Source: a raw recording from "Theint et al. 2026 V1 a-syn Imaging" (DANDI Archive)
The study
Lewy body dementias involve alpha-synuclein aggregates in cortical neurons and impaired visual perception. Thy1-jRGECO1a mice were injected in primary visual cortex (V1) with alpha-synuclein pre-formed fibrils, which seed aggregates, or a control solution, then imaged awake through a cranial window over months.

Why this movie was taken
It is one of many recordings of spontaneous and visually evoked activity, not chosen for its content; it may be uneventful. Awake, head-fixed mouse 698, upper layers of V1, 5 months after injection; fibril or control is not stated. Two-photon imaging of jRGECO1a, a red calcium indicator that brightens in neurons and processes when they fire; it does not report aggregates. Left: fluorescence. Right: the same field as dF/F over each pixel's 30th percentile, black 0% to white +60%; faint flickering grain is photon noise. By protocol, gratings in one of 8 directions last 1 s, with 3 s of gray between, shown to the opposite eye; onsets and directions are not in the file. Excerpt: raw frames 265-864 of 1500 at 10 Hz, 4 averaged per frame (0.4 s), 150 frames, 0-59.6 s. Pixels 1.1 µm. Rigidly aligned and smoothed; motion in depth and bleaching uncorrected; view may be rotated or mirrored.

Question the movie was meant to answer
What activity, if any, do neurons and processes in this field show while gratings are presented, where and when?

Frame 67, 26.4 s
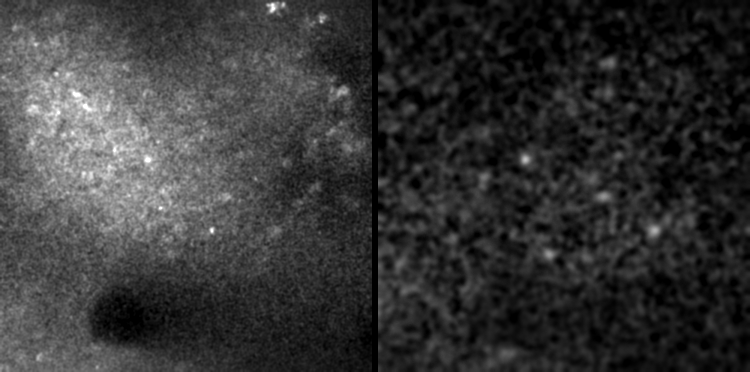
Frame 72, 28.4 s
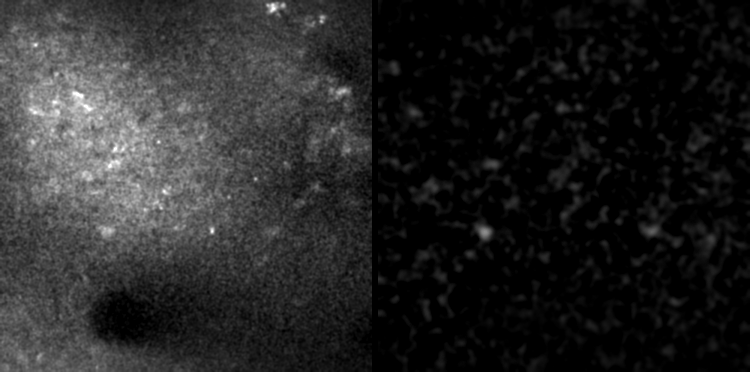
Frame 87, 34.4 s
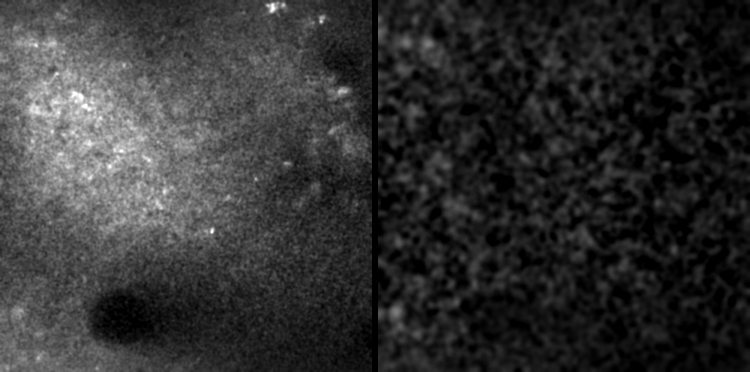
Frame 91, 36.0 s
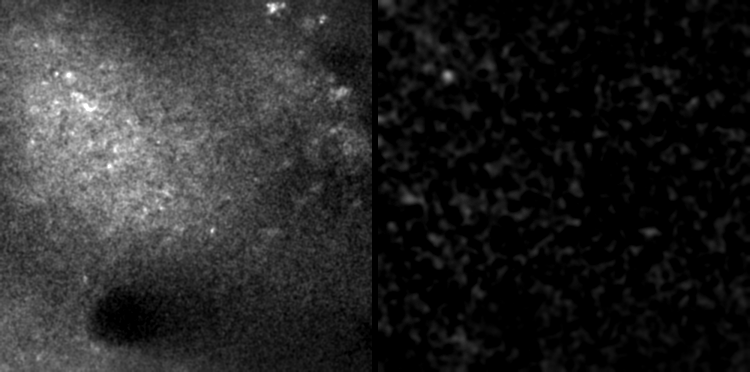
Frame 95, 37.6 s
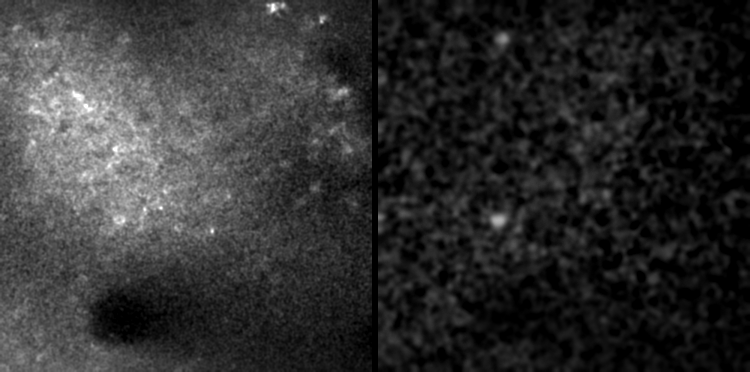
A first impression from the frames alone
Activity patterns may repeat after 32 s, the length of one full set of eight gratings. The notes place the same three sites together at 26.4 s and again at 58.4 s, exactly 32.0 s or eight 4 s cycles apart, and the outer-flank element follows both times (27.2 and 59.6 s). Other sites have pairs near this lag: tapering-end element 1.2 and 33.2 s, core element 3.2 and 35.6 s, vessel-edge element 8.0 and 40.8 s, then 20.0 and 52.0 s. If the eight directions were shown in a fixed order, a 32 s repeat is what direction-tuned neurons would produce, and rough tuning could be recovered without the stimulus log. The pairs were picked afterwards, only one full repeat fits in the excerpt, and there are failures: the strong 13.2 s event has no clear counterpart at 45.2 s. Randomised order would make this coincidence.

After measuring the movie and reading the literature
Visual cortex activity partly repeats every 32 seconds
In three of four one-minute clips of mice watching moving stripes, and in neither of two clips made in the dark, the pattern of active spots tended to return after 32 seconds, as expected if eight stripe directions were shown in one fixed repeating order; that order itself could not be checked.

Neurons in primary visual cortex prefer particular directions or orientations of a moving grating (established; shown for this mouse line in PMC6181368). If eight gratings are shown every 4 s in a fixed order, each tuned cell should fire again 32 s later. The first reader suspected this from a few pairs of flashes.

The decisive tests could not be run: there is no stimulus log, and only 60 s of each recording is available. This clip alone is marginal: lag 8 against its neighbours gives p=0.10-0.19, and an event-based test 0.07-0.10. The strong 13.2 s event does not return, and only 8 of 58 sites have an event pair at 32 s, though just 2 do at 28 s and 4 at 36 s.

The flashes themselves are real. All three named sites brighten at both 26.4 and 58.4 s, at z 3.6 to 5.4 (seen). Of five other claimed pairs, two are clear at exactly 32.0 s, two are 0.4-0.8 s off, and the core pair was weak. Across all sites, the pattern resembles itself most at 32.0 s out of every lag from 4 to 48 s. Duplicated frames are excluded.

Other movies decide more. Pooled over all four grating clips, eight trials beat seven and nine (p=0.004-0.017), and the two other mice alone give 0.006-0.007; two spontaneous clips show nothing (p=0.84-0.90). Simulated random orders, including ones shuffled within each set of eight, reach the observed pooled value from three mice in about 1% of runs or fewer. Against this, the second clip of this same mouse is not significant alone, and event-based tests are not significant in any clip.

The likeliest account is ordinary tuning plus a fixed repeating order, about 75%; coincidence under a random order is the main rival. What is seen is a small pooled excess in three mice; order, directions and tuning are inferred. Steady 45-degree rotation is disfavoured because lag four is not raised. A scrambled order with matching orientations three or five trials apart is possible, but the evidence at five is weak.

I could not read the source paper; the record does not give the order. Showing eight gratings in fixed order is published practice (PMC9789112), so a cycle-length repeat is expected biology. Its use is practical, for recordings without a log. Nothing here bears on alpha-synuclein, since treatment is unknown.

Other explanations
(a) Randomised order with coincidental matches: about 20%. For: post hoc pairs, marginal p here, second 698 clip null, no 45.2 s repeat. Against: pooled p above and simulated random orders reaching the observed value in 0.1-1.2% of runs.
(b) The 4 s rhythm with untuned responses: under 5% as a full account. It predicts 28 and 36 s as strong as 32 s; here 0.028 and 0.008 vs 0.068, 2 and 4 sites vs 8.
(c) Slow rhythm of arousal, running or vasomotion: about 3%. Predicts a broad peak, and presence in spontaneous clips; neither seen. Behaviour was not recorded in the file. A 29.6 s peak in the mouse 1028 spontaneous clip shows that two large population events alone can make such a lag.
(d) Artefact of processing: about 2%. Averaging 4 frames sets 0.4 s resolution and cannot create a 32 s lag; rigid alignment and display projection likewise (inference); no duplicated frames; even screen light is removed by surround subtraction. The 60 s excerpt is a real limit: fewer than one full repeat beyond the first. Stimulus-locked depth motion is not excluded.
(e) Fixed order turning steadily by 45 degrees: not favoured; orientation-tuned cells would recur at lag 4, which is not raised (pooled p=0.57).

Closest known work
Nearest: PMC9789112 (opened), two-photon imaging of mouse V1 with 8 drifting directions in sequential order 0 to 315 degrees, 5-10 trials each. Same: a fixed order of eight gratings, from which a repeat at the cycle length follows. Differs: 4 s gratings, 10 s gray, GCaMP6f, order known. Left as new: only that an unlogged order leaves a trace in this dataset.
PMC6181368 (opened): Thy1-jRGECO1a mice, tuned V1 responses to 8 drifting directions; same indicator and tuning; anaesthetised, stimulus known.
PMC10959658 (opened): circular structure recovered from V1 grating responses; many random angles, large populations, known stimuli.
PMC9981605 (opened): random versus rotating grating sequences in V1; about expectation.
PMC8397766 (opened): stable grating responses over weeks.
PMC8643497 (opened): alpha-synuclein cortex imaging; no grating data in the passages searched.

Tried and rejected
Circular shift of each site's trace as a null: keeps each site's own 32 s autocorrelation, so uninformative. Trial vectors without drift removal: a negative trend with lag hid structure; drift was then filtered and, separately, neighbouring lags contrasted. The filter depresses lags 1-2 and inflates lag 3 even in spontaneous clips (p=0.001 and 0.035), so lag 3 is used only unfiltered. Modulus scan: 8 gives p=0.030, 0.009, 0.031 in mice 698, 284, 969 but 0.126 in the second 698 clip; 11 is also significant in mouse 284 and 6 in mouse 969. Aligning mice by raw frame number: inconclusive. Lag profiles correlate 0.36-0.71 between the three mice, but this uses filtered data, so it is weak support. Event-based permutation: not significant in any clip. Site counts at 32 s are not exceptional in the other clips: 30 of 132 (mouse 284) and 17 of 124 (mouse 969), above 28 and 36 s but below 12 s.

